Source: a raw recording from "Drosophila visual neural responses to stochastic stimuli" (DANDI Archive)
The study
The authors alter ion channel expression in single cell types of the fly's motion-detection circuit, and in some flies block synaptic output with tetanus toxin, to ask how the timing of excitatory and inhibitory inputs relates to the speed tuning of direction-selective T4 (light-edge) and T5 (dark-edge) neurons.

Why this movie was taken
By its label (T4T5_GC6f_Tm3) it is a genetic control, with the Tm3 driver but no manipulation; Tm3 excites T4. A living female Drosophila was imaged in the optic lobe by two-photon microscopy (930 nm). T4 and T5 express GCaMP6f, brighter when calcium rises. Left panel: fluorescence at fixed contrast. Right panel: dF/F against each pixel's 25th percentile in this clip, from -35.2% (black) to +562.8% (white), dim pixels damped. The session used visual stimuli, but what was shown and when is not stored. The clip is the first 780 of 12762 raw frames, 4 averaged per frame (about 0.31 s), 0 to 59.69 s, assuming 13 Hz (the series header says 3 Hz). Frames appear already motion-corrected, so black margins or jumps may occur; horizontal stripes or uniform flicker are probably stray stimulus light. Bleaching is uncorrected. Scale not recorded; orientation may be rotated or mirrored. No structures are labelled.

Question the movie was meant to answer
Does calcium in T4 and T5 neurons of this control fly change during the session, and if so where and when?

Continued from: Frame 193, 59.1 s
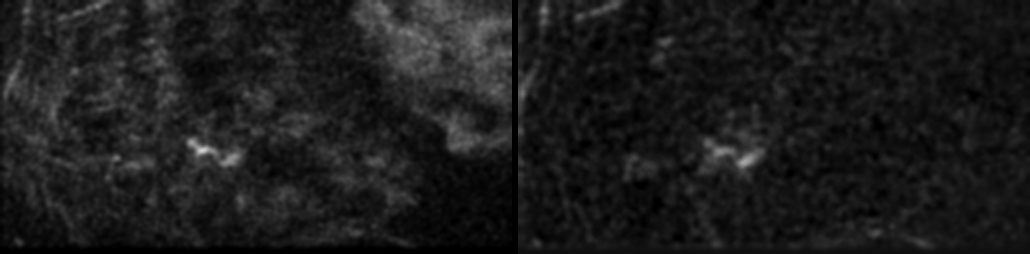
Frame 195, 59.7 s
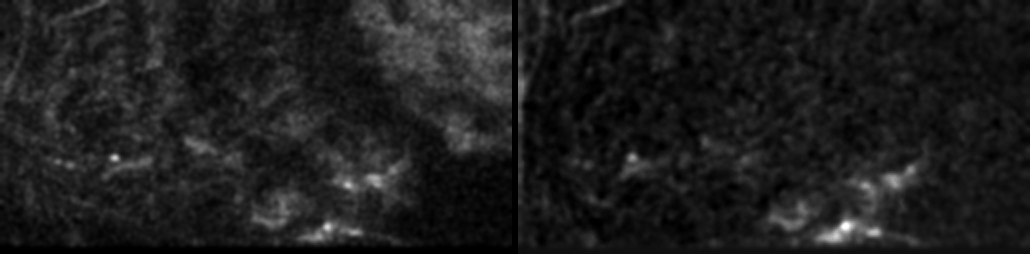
T4 and T5 terminals at the lower neuropil margin near the dense mass are recruited as the central zigzag terminal recovers. The zigzag terminal keeps its place while falling from about 130% dF/F at 59.1 s to 70% at 59.4 s and 50% at 59.7 s, as when calcium entry stops and GCaMP6f decays. A lower-margin process rises at 59.4 s and becomes very bright at 59.7 s, joined by a curled terminal and a row of boutons closer to the dense mass.

These are almost exactly the terminals that opened the sweep at 11.4–11.7 s, again following the oblique band and zigzag response and again while stray light rises. Several neighbouring columns are probably being depolarized by a light edge entering on that side, the same stimulus repeating after about 48 s. If so, T4 cells are the likely source. The clip ends during this rise, so the onward direction is not seen.

A fibre at the upper outer margin disappears at 59.4 s and returns at 59.7 s, so focus may have shifted briefly. The terminals instead change steadily across both steps, which favours real calcium entry.

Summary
T4 and T5 neurons compute motion direction by comparing differently timed inputs from neighbouring columns. Preferred motion depolarizes them, calcium enters, and GCaMP6f brightens. Their terminals, probably in the lobula plate, are mostly near baseline between brief, ordered responses.

Four sweeps cross the neuropil, each in about 2.5–3 s. At 11.4–13.8 s and 23.4–26.2 s activity spreads from the lower margin beside the dense mass to the outer side and then the upper edge. At 32.6–35.1 s and 44.6–47.4 s it runs the other way, along two clear tracks. An oblique band and a zigzag terminal respond at 9–11 s and again at 57–59 s, each time followed by the same lower-margin terminals (11.4 and 59.4 s). A less ordered activation comes at 48.3–49.5 s. Stray stimulus light in the tissue-free corner rises during the first and third sweeps and falls during the second and fourth, so light and dark edges probably alternate, driving T4 and T5 in turn. Marginal fibres are probably T4/T5 neurites in the chiasm; some carry calcium, and refocusing adds to their changes.

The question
Yes. Calcium in T4 and T5 neurons changes during the session, in brief local rises that hold their places, recover and recur at the same sites. Other control flies in the dataset show responses at nearly the same clip times, with sweeps reversed in the same way, so the main responses are stimulus-driven. The best evidence here is 11.4–13.8, 23.4–26.2, 32.6–35.1 and 44.6–47.4 s, plus the zigzag terminal at 57.8–59.7 s. Within-plane movement is small, but focus changes and saturation leave exact amplitudes uncertain. Terminal signals typically halve in about 0.3–0.6 s, not far from GCaMP6f's own decay (PMC5138832), which favours the assumed 13 Hz; at the header's 3 Hz all times would stretch about fourfold. Stray light raises dF/F slightly in the dimmest tissue. The exact stimulus, the layers, and T4 versus T5 remain inferences.

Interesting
1. Sweeps in opposite directions use interleaved sites. From the fibre side toward the dense mass, the outer and central tracks respond to one direction, and the beaded column and innermost track to the other. In other work the four lobula plate layers, stacked front to back, prefer front-to-back, back-to-front, upward and downward motion (PMC5582866), so these tracks may be the four layers, driven by oblique motion. I am confident in the reversal and moderately confident in the layers. Cardinal edges with a layer marker would test this.

2. The dense mass responds slowly. Its compact site reaches about 190% dF/F at 16.3 s, near doubles again at 33.2 s, and takes seconds to decay; a ring with a thin process rises and fades at 50–56 s. T4 and T5 cell bodies lie in the lobula plate cortex (PMC6797552), so this may be somatic calcium. Confidence is moderate. Volumetric imaging with a calcium-insensitive label would separate it from refocusing.

3. Responses with rising stray light (probably T4) include the strongest, at 13.5 and 33.2 s. A few sites outlast any likely stimulus, as at 18.8–21 s and 40–44 s, perhaps from spontaneous activity. Confidence is low. A stored stimulus trace and recordings in darkness would test both.

